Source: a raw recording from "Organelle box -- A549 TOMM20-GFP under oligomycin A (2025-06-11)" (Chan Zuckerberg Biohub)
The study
Live A549 human lung adenocarcinoma cells, endogenously GFP-tagged at TOMM20 (mitochondrial outer membrane), were given oligomycin A (0.5 or 5 uM), which blocks mitochondrial ATP synthase, or the vehicle DMSO, and imaged in 3D on a spinning-disk confocal from 3 h or 21 h after treatment.

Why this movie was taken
It is one of nine fields of an uninfected DMSO control (well 01), one recording in a collection comparing vehicle with two drug doses at early and late times. Four panels show one field: top left, TOMM20-GFP; top right, brightfield, one plane; bottom left, nuclear stain; bottom right, merge, GFP green and nuclei magenta. Scale is 0.349 µm per pixel. There are only 3 frames, at 21, 22 and 23 h after DMSO, so cells can move, divide or detach unseen between them. GFP is a maximum projection that may not span the whole cell depth. Fluorescence is shown at fixed contrast with gamma 0.7, and the brightest parts can saturate. Bleaching, drift and focus are uncorrected. Fields may overlap and are not independent replicates. The recording was not chosen for what it shows.

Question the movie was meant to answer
What do the mitochondria, nuclei and cells look like under vehicle alone, and what, if anything, changes over these two hours?

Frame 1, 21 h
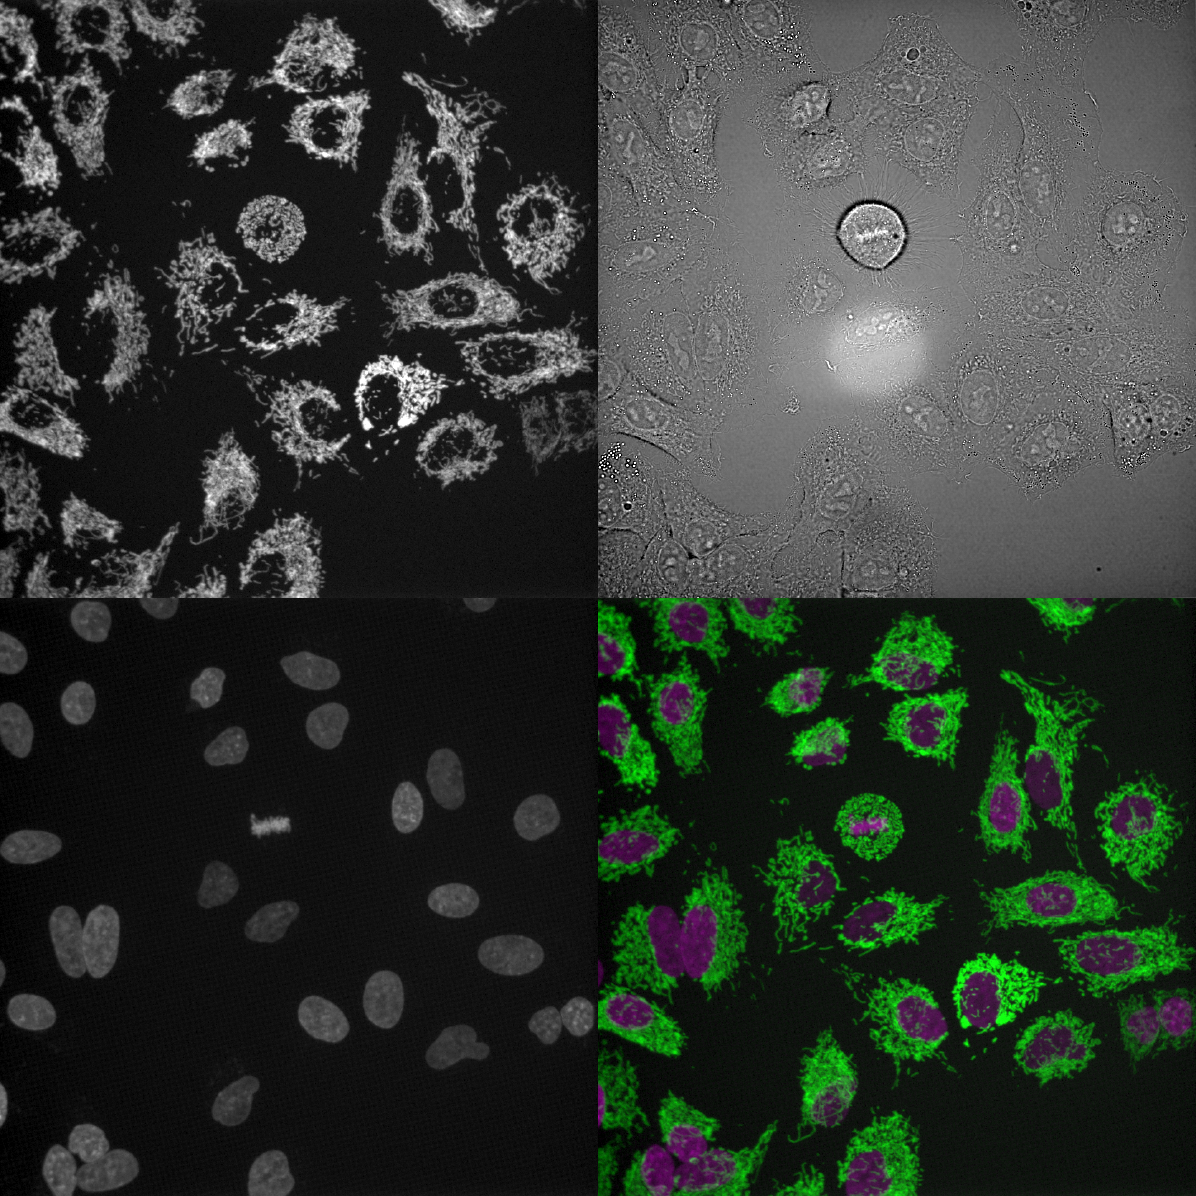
These A549 cells carry GFP on TOMM20, a receptor of the outer-membrane complex that imports proteins made in the cytosol, so the signal outlines mitochondria but does not report their membrane potential or ATP output. Inside, respiration drives proton pumping and ATP synthase uses the gradient to make ATP, while fusion, fission and transport along microtubules shape the network. Oligomycin blocks that synthase in sister wells; here DMSO alone shows the baseline against which drug effects must be judged.

At 21 h most cells are spread, interphase cells with smooth oval nuclei and visible nucleoli, though one nucleus already carries a knob-like lobe. Their mitochondria form a dense mesh around the nucleus that loosens into separate tubules toward the periphery, as expected where fusion keeps pace with fission, although one time point cannot show that balance. One cell is in metaphase: it has rounded up on retraction fibres, its condensed chromosomes line up in a plate, and its mitochondria are short pieces scattered through the cytoplasm. In other cells, CDK1-cyclin B1 phosphorylates Drp1 and promotes this fragmentation, helping both daughters inherit mitochondria (PMC8595210). Two small neighbouring cells nearby are possibly recent daughters.

The population also varies without drug: one cell has unusually bright, thickened mitochondria with clumps, perhaps from stress or higher TOMM20, and a pair at the field edge is dim.

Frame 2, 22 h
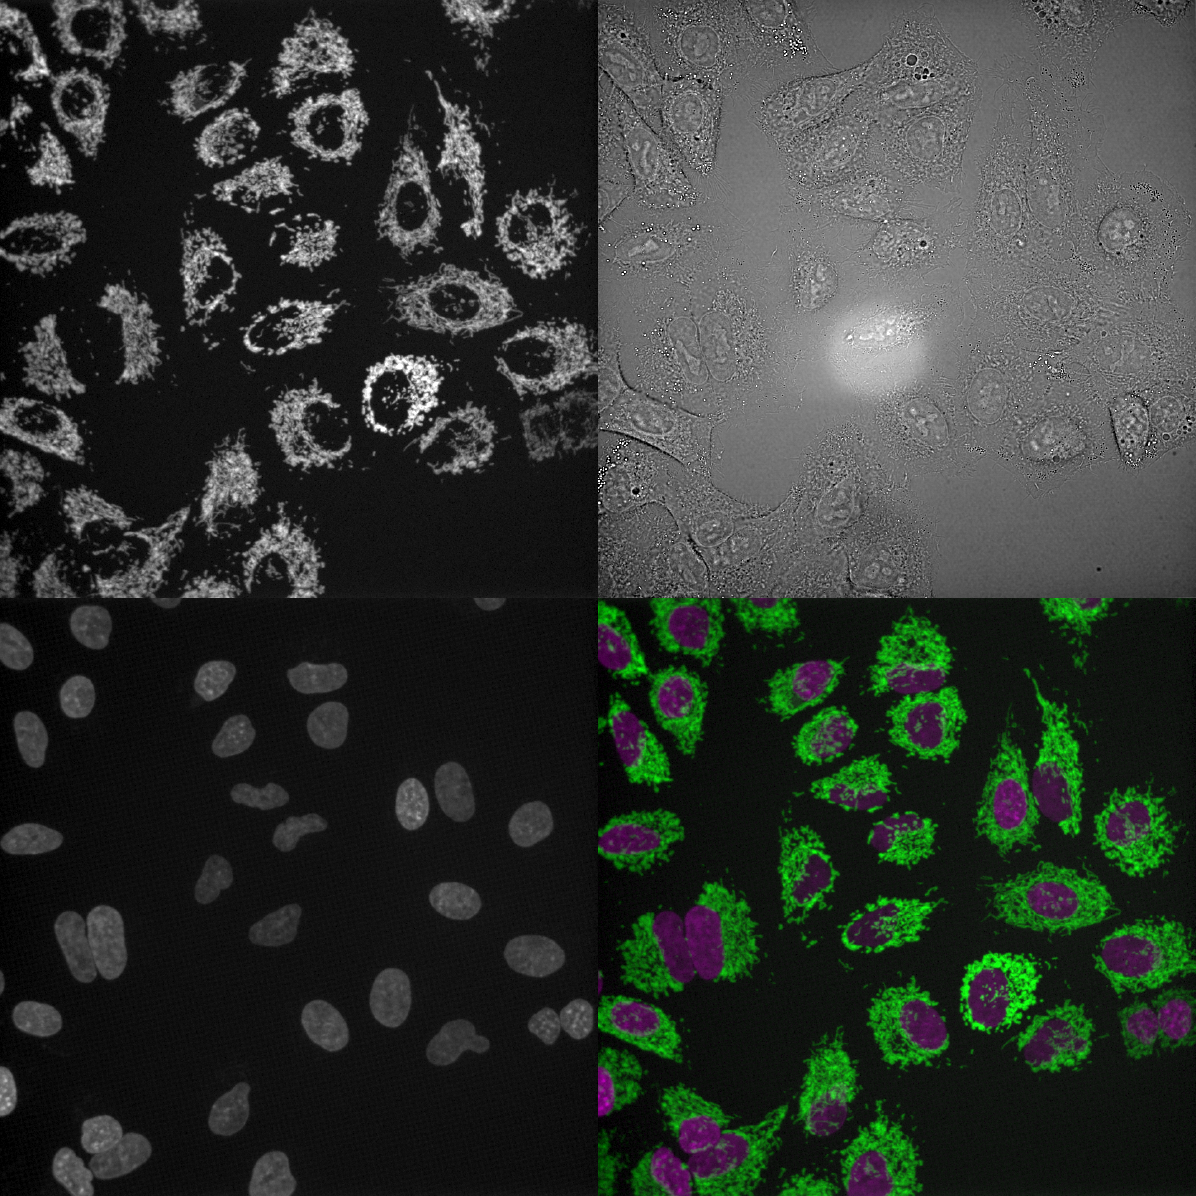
The metaphase cell has completed division within the hour, unseen between frames. Two flattened daughters occupy its place, each with a decondensed but small, bent nucleus (about 150 µm², against roughly 200 µm² for many interphase neighbours), as expected in early G1 while the nucleus re-expands. Both inherited mitochondria, still mostly short rods and dots gathered largely to one side of the nucleus, so fusion has probably not yet rebuilt a network. The two small cells beside them have spread further, which supports their being recent daughters.

Many interphase cells now have shorter mitochondria with fewer long tubules reaching the periphery: separate pieces there average about 1.9 µm, down from 2.3 µm. The brightest cell's clumps have given way to short, thick bodies around its nucleus. Others, such as the spindle-shaped cell above it, keep a filamentous mesh. Fission or retraction therefore probably outpaces fusion and outward transport. Other vehicle fields shorten over the same hour, including one only 3 h into DMSO, so a stress shared across the recording, perhaps light or conditions on the microscope, fits better than long DMSO exposure or anything peculiar to these cells. Oligomycin cannot be the cause here.

Most nuclei stay smooth, but the lobed one persists, one has flattened into a bar and another has gained a notch. Their dye signal is steady, and no cell evidently dies.

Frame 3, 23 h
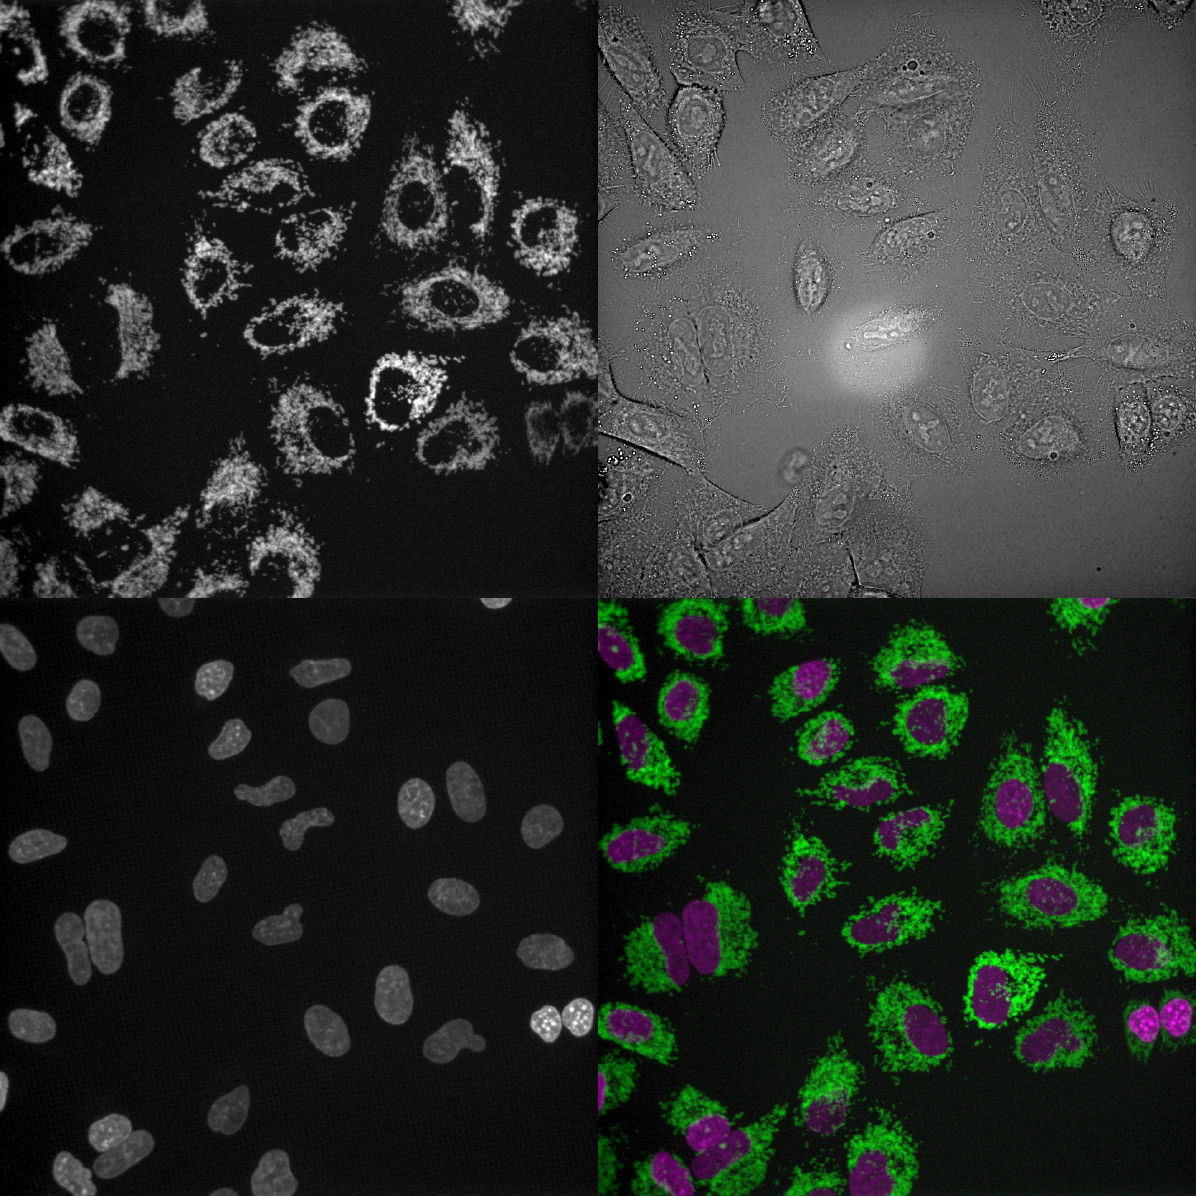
Mitochondrial fragmentation persists in most of these vehicle-treated cells while the mitochondria draw closer to the nucleus. The area they occupy has fallen by nearly a fifth since 21 h, and the outermost tenth begins about 9 µm from the nearest nucleus instead of 11 µm. The spindle-shaped cell keeps a mesh beside its nucleus, but most of its outer filaments are now short pieces; the tall cell beside its partner has lost the mitochondrial strand reaching into its tip. Some whole cells contract too: at least three spread cells now have compact bodies with dark rims, two of them on retraction fibres. Fission probably still outpaces fusion, and shrinking cells carry the remainder inward. Imaging light or culture stress could be the cause, although a focus change may contribute. Network shape does not show whether ATP supply has fallen.

The two daughters spread their mitochondria farther around the nucleus, but their nuclei remain bent and the network is still in pieces. As their neighbours are fragmented too, this may be the shared stress rather than slow post-mitotic rebuilding.

Both nuclei of the dim TOMM20 pair brighten about 2.4-fold and 3.2-fold without shrinking, so compaction alone cannot explain it. One nucleus at the field edge also brightens nearly threefold, and several others rise by 25–60%. Other vehicle fields brighten patchily in this same hour, so the cells probably take up or retain more dye, perhaps under stress. The pair stays attached, so death is not established. Several nuclei become more indented, one gaining a knob and another a pinched waist.

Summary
In A549 cells, mitochondria are continually joined by fusion, cut by fission and carried along microtubules. TOMM20-GFP shows the resulting outer-membrane shape, not membrane potential or ATP output. At 21 h most vehicle-treated cells held a perinuclear mesh with tubules reaching the periphery, while one rounded metaphase cell had short, scattered mitochondria. By 22 h two flattened cells with small, bent nuclei occupied its place, most simply its daughters, each with mitochondria; division itself fell between frames. Most shortening came in this first hour: separate peripheral pieces fell from about 2.3 to 1.9 µm on average, and were 1.8 µm at 23 h. Over both hours the mitochondria drew toward the nucleus, their area fell by nearly a fifth, and by 23 h several cell bodies had contracted. Fission probably outpaced fusion, with retraction. The daughters' networks stayed fragmented. Between 22 and 23 h both nuclei of the dim TOMM20 pair and one at the field edge brightened two- to threefold, and several others brightened less. Most nuclei stayed smooth, but one was lobed throughout and several others became notched or pinched.

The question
The movie answers it partly. At 21 h it clearly shows the vehicle appearance: attached, spread cells, mostly oval nuclei and tubular mitochondrial networks, with cell-to-cell variation. By 22 and 23 h these networks are shorter, more punctate and closer to the nucleus in most cells, so the vehicle baseline is not static. One mitosis finishes, no cell clearly dies, and nuclear dye rises in some cells. Two other fields of this well, and one from a vehicle well first imaged 3 h after DMSO, show the same shortening, retraction and late nuclear brightening. The changes therefore follow time in the recording better than time in DMSO. Light, conditions on the microscope or culture stress remain possible, and focal drift could contribute; there is no untreated or unilluminated control here. A field given 5 µM oligomycin also fragments and retracts as it is recorded, so fragmentation in drug wells must be compared with vehicle at the same frame. A few fields from two vehicle wells cannot establish the cause.

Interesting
First, fragmentation spreads across neighbouring cells within two hours and recurs in separate vehicle wells. This could reflect a shared stress activating Drp1 or OMA1-mediated OPA1 cleavage; in retinal cells, 12 h of blue light shortens mitochondria in a Drp1-dependent way (PMC6277708). I am confident of the shape change, less so of fission or of light as the cause. Compare fields first imaged at 23 h with this one, using full stacks; inhibit Drp1 and blot OPA1.

Second, nuclear dye jumps between 22 and 23 h in some cells, including both neighbours of the dim pair, but not in others close by. Nuclear area does not shrink, so more dye is probably entering or staying. The record does not name the stain. If it is Hoechst, loss of ABCG2 export is one possibility, and that dye can itself disturb mitochondrial potential (PMC5381900), although here fragmentation came first. The brightening is clear, its meaning uncertain. Image every few minutes with caspase and membrane-integrity markers, with and without an ABCG2 inhibitor and with the dye left out.

Third, the daughters' nuclei remain bent for at least an hour, with mitochondria crowded beside them. The centrosome and its microtubules may indent the re-forming nucleus; in HeLa cells, misplaced microtubules at mitotic exit cause lobed nuclei (PMC4350100). The shape is clear, the mechanism a guess, especially as undivided cells' nuclei also become indented. Label centrosomes, microtubules and lamin, then briefly depolymerise microtubules after division.

